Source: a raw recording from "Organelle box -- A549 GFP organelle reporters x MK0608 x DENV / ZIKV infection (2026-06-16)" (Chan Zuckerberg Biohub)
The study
Live A549 human lung adenocarcinoma cells carry one GFP organelle marker and one mCherry virus reporter. Wells combine MK-0608, an inhibitor of viral genome replication, or its solvent DMSO with no infection or with dengue or Zika virus.

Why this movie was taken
It is one of 16 fields of the Zika plus MK-0608 (30 µM) well; uninfected and DMSO wells are the comparisons. Nobody chose it for what it shows. Top left: GFP-SEC61B, an endoplasmic reticulum (ER) marker, as a maximum projection that may not span the whole cell depth. Top right: label-free phase, one plane. Bottom left: mCherry pAL17, a Zika translocation sensor; from general knowledge, such sensors are anchored in the ER and move to the nucleus once cut by the viral protease. Bottom right: merge, GFP green, mCherry magenta. Spinning-disk confocal, 0.353 µm per pixel. Four frames, at 0, 6, 12 and 18 h after the first; filming began a few hours after virus was added, dose not given. Cells can move, divide or detach unseen between frames. Contrast is fixed, gamma 0.7, and bright parts can saturate. Bleaching, drift and focus are uncorrected.

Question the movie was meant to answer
With virus and MK-0608 both present, do sensor location, ER pattern or the cells change over 18 h, and if so, when and in which cells?

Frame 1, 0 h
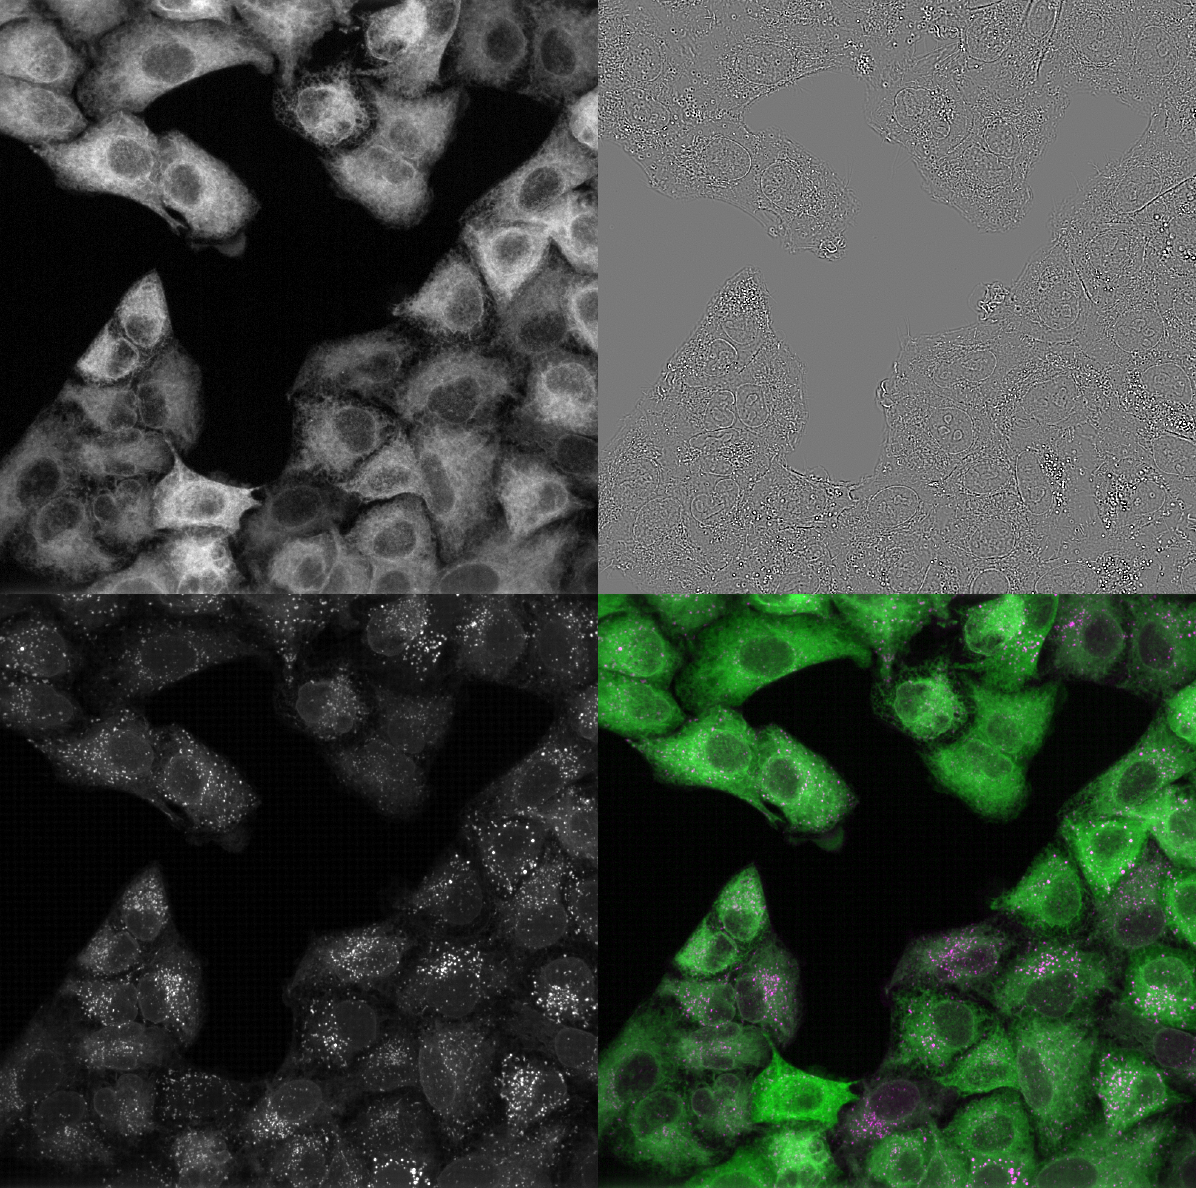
These A549 lung epithelial cells carry a test for Zika infection in their ER, the membrane where flaviviruses translate their polyprotein and build replication sites. GFP-SEC61B, part of the protein translocation channel, marks that membrane. Zika's NS2B-NS3 protease works at the same surface and should cut the sensor from its anchor, letting mCherry enter the nucleus. MK-0608 is a nucleoside analogue, known to block the viral polymerase, so incoming genomes could be translated but not amplified. If it works, most cells should make too little protease to relocate the sensor or remodel the ER.

At this point the cells show no clear sign of infection. They lie flattened in a patchy sheet around open ground, with SEC61B spread as a fine network out to the edges and around the nuclear envelope, leaving nuclei dark. SEC61B levels differ between neighbours, probably through unequal expression. A few cells left of and below the gap already have lobed or split nuclei, as do some cells in an uninfected well, so nuclear shape alone will be weak evidence of infection. The sensor forms a dim cytoplasmic haze, faint nuclear rims and many bright puncta, often clustered beside the nucleus. The puncta are probably mCherry collecting in lysosomes, where it resists degradation, though no marker tests this. Some nuclei hold a weak haze but none stands out brightly, so this is the baseline; it cannot tell blocked infection from infection too early to detect, or from cells that virus never entered.

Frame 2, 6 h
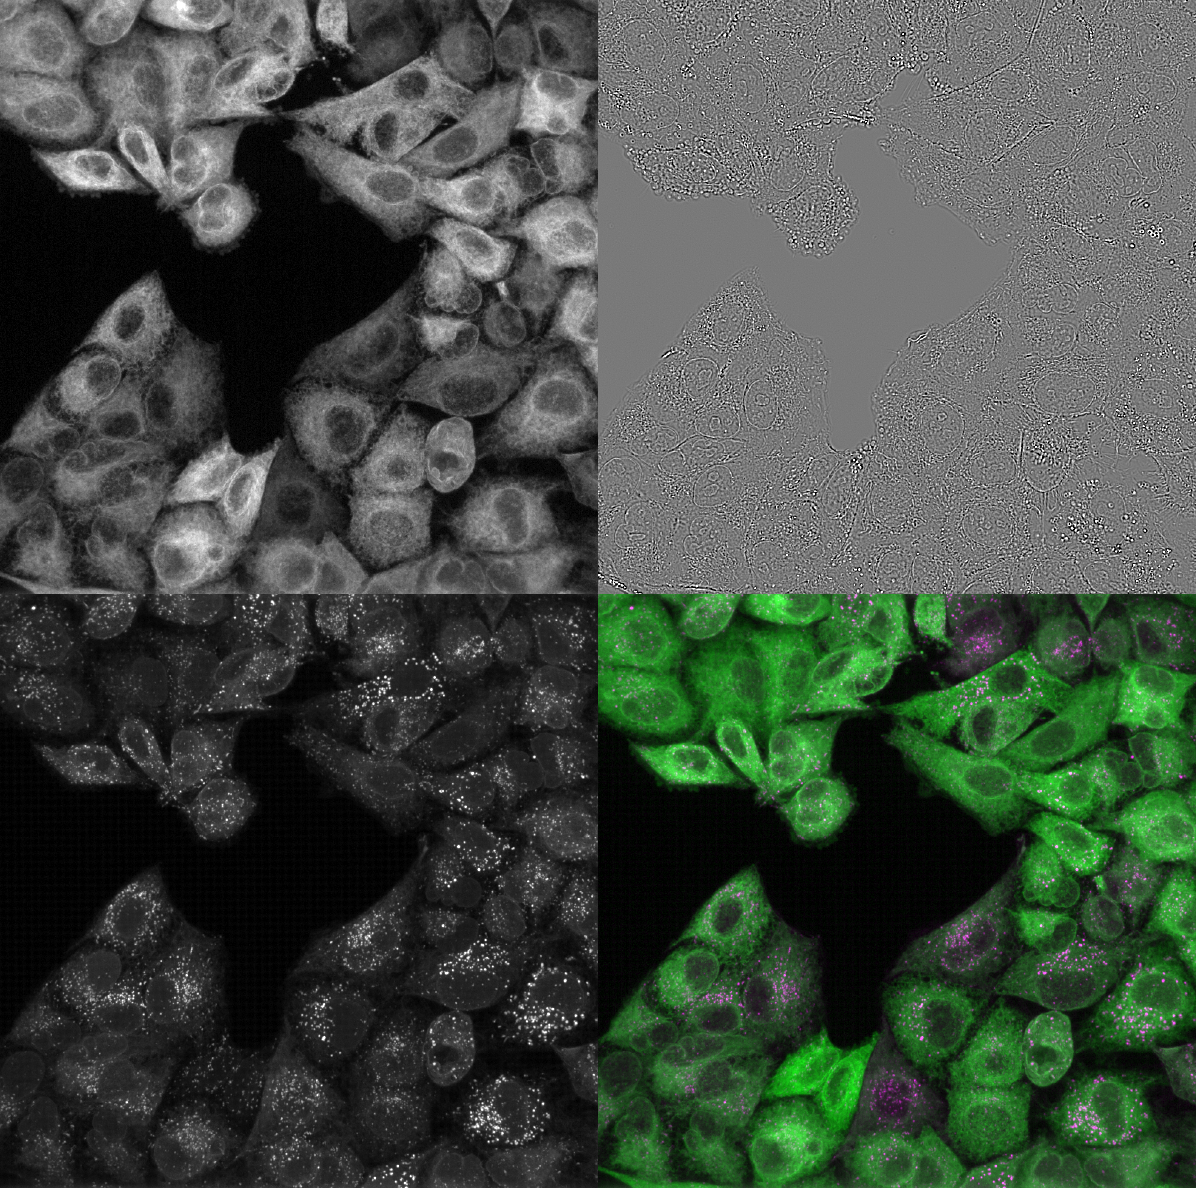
Over these six hours the A549 cells kept moving and probably dividing, without clear signs of productive Zika infection. Open ground fell from about 28 to 19% of the field as cells of the upper sheet and right margin spread into it. Where one cell with unusually high SEC61B stood at the lower edge of the gap, two adjoining cells now share that level, most likely its daughters. At the upper sheet's free edge, two broad cells have given way to four small ones, probably two more divisions, though all these fell between frames. Two of the four have indented nuclei with SEC61B slightly denser in the hollow, a shape also found in uninfected cells. To the right of the high-SEC61B pair, a smooth oval cell has a dark centre free of both SEC61B and sensor, with no clear nuclear rim. It is probably in mitosis, when the envelope opens and chromosomes exclude ER; similar cells appear in uninfected wells.

The sensor stays in puncta and cytoplasmic haze, and no nucleus has clearly filled with mCherry. SEC61B still forms a network and nuclear rims, without obvious new compact patches. This fits too little protease to relocate the sensor, but it is no evidence that MK-0608 is working: at the same time the Zika plus DMSO fields also lack brightly filled nuclei, although some of their cells have already begun gathering ER.

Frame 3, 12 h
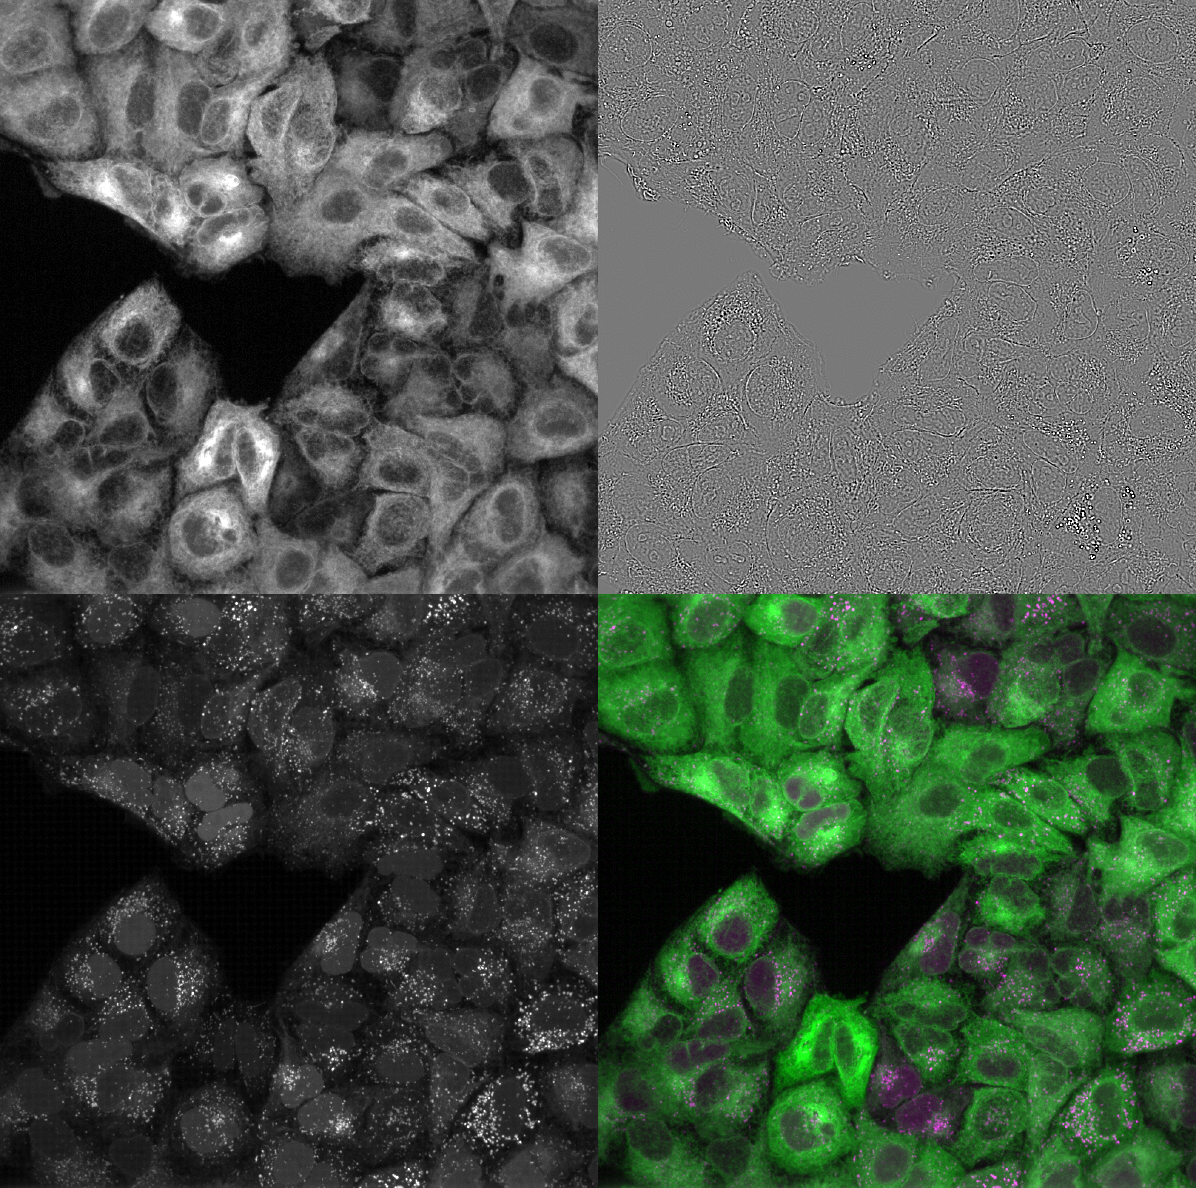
Many A549 cells have now moved the sensor into their nuclei, the first sign of active Zika protease. mCherry in the nucleus is roughly twice that of the surroundings in a touching pair at the upper sheet's edge, in the cluster left of the gap and in a low-SEC61B pair that probably arose from one cell since 6 h. The pair with the highest SEC61B carries little sensor, so its nuclei look dim, but they too have risen from just below to about 1.3 times their surroundings. Broad upper-left cells still have nuclei no brighter than their cytoplasm, so a focus shift alone is unlikely. NS2B-NS3 has probably cut enough anchored sensor to free mCherry. Uninfected wells, with or without MK-0608, show no such filling at this time, which argues against crowding, drug or virus-independent cleavage. MK-0608 has therefore not fully blocked infection, yet many more nuclei are filled in the Zika plus DMSO fields, as expected if the drug delays it.

SEC61B is gathering too. Bright patches lie beside indented nuclei in the touching pair, in the cells next to it, in the high-SEC61B pair and in the cell just below, possibly ER remodelled for replication, while upper-left cells keep an even network. Puncta persist, as expected if they hold old, already internalised mCherry. The sheet keeps spreading and open ground is down to about 11% of the field, so the cells remain motile and attached.

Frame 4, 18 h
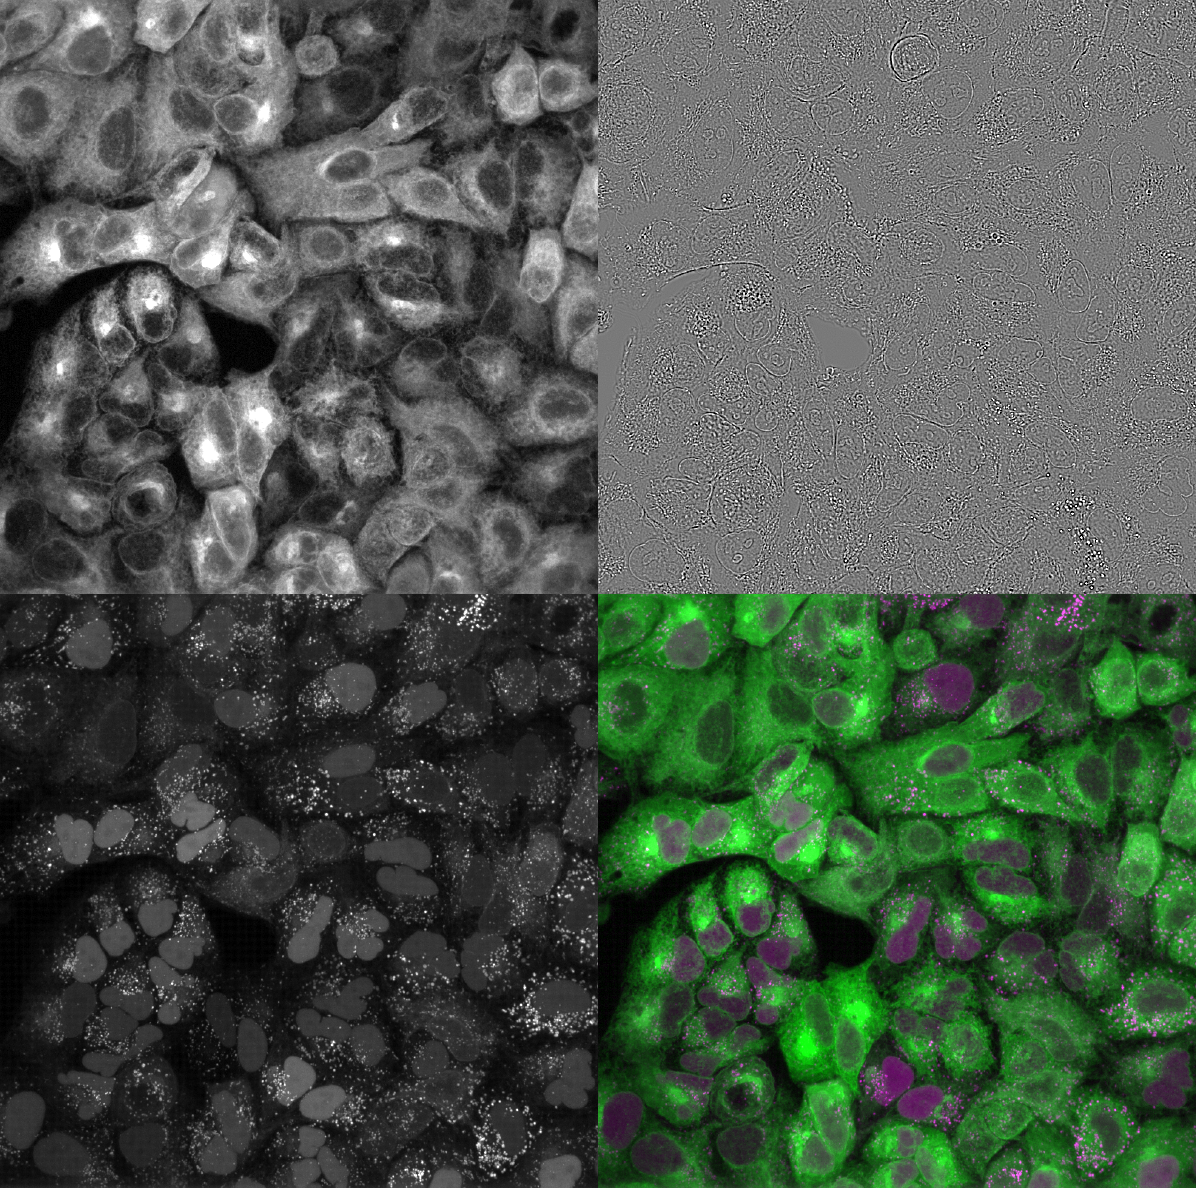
Infection now appears to be progressing despite MK-0608: free mCherry has built up in many more A549 nuclei, and the ER is reorganising in many of the same cells. In the touching pair and the low-SEC61B pair, nuclear mCherry is about 1.5 and 2 times its 12 h level. Around the shrinking gap, SEC61B has drawn into compact patches beside mCherry-filled nuclei, many of them indented or lobed against the patch. Zika is known to gather ER into a compartment next to the nucleus and to dent the nucleus beside it (PMC8699624), so sustained viral protein synthesis and some genome replication probably underlie both changes. In the high-SEC61B pair the patches begun by 12 h are now compact; its nuclei look dim because these cells hold little sensor, yet they now reach about twice their surroundings. The low-SEC61B pair has bright nuclei and faint SEC61B patches, so marker level shapes how strong each sign looks.

Several upper-left cells keep an even network and darker nuclei, so infection is uneven. The uninfected fields, with or without MK-0608, have crowded just as much without filled nuclei or compact patches, so crowding or a general drug effect is an unlikely cause. One small cell near the top has rounded up, either dividing or dying, but most remain spread and attached. The Zika plus DMSO fields have brighter nuclei in most cells, larger ER masses and some fragmenting cells, so infection is less advanced here, probably because MK-0608 slows it.

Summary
Zika translates and replicates on the ER. Its protease should cut the ER-anchored sensor there and release mCherry into the nucleus, while MK-0608 should limit protease by blocking genome amplification. At 0 h these A549 cells kept SEC61B mostly in an even network and around nuclei, a few of them already lobed, with the sensor in haze and puncta, probably lysosomal. At 6 h cells had moved and several had probably divided, but no nucleus had clearly filled.

By 12 h mCherry stood out in many nuclei, brightest in a touching pair at the gap edge, and SEC61B was gathering there, in adjoining cells and in the high-SEC61B pair. By 18 h many more nuclei were filled, and many cells around the gap held compact SEC61B patches against indented or lobed nuclei. This sequence fits protease building up and ER being drawn into replication compartments, so infection probably progressed despite the drug. Most cells stayed attached, and open ground fell from about 28 to 3% of the field. Some upper-left cells kept even ER and darker nuclei.

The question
Largely answered. Sensor location and ER pattern both change. The 0 and 6 h frames show no clear response. The sensor becomes nuclear in many cells between 6 and 12 h, alongside early ER gathering in several, and both changes are widespread at 18 h, especially around the gap. Response is uneven, and most cells survive. Neither change appears in the uninfected fields examined, with DMSO or with MK-0608, so both probably depend on virus. In two Zika plus DMSO fields most nuclei are already filled at 12 h, and by 18 h nuclei are brighter, ER masses larger and some cells fragmenting. The brightest nuclei here at 18 h resemble those at 12 h without drug. MK-0608 therefore probably delays or weakens infection without stopping it. In Vero cells the same compound almost completely blocked Zika antigen at 11 µM (PMC4862633), so escape at 30 µM may reflect cell type, dose of virus or time of drug addition. These are single wells, and overlapping fields are not replicates. Six-hour sampling cannot say which change comes first within a cell.

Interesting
Many nuclei are lobed or indented where they meet SEC61B patches at 18 h. In infected glioma cells the nucleus is typically bean-shaped beside the Zika compartment (PMC8699624), and the deepest lobes here occur in the DMSO wells. Yet some nuclei were lobed at 0 h and in uninfected wells, so the compartment may deepen existing lobes as well as make new ones. Tracking nuclear outlines from before infection, with lamin and tubulin labelled and microtubules disrupted, would test this.

The two readouts look mismatched, but mostly because the reporters are unequal. The high-SEC61B pair shows strong patches and dim nuclei, yet its nuclear mCherry rises from slightly below to about twice its surroundings. The low-SEC61B pair has bright nuclei and only faint patches. Filming every 30 minutes, normalising each signal to its own total and staining viral protein would show whether any real lag remains.

That low-SEC61B pair probably arose from one cell between 6 and 12 h, and both nuclei are filled at 12 and 18 h. The high-SEC61B pair, probably born before 6 h, also changes together. Daughters may inherit infection and progress together, which could contribute to local clusters. This is tentative, since neighbours could be infected separately. Lineage tracking and comparing sisters with unrelated neighbours would test it.

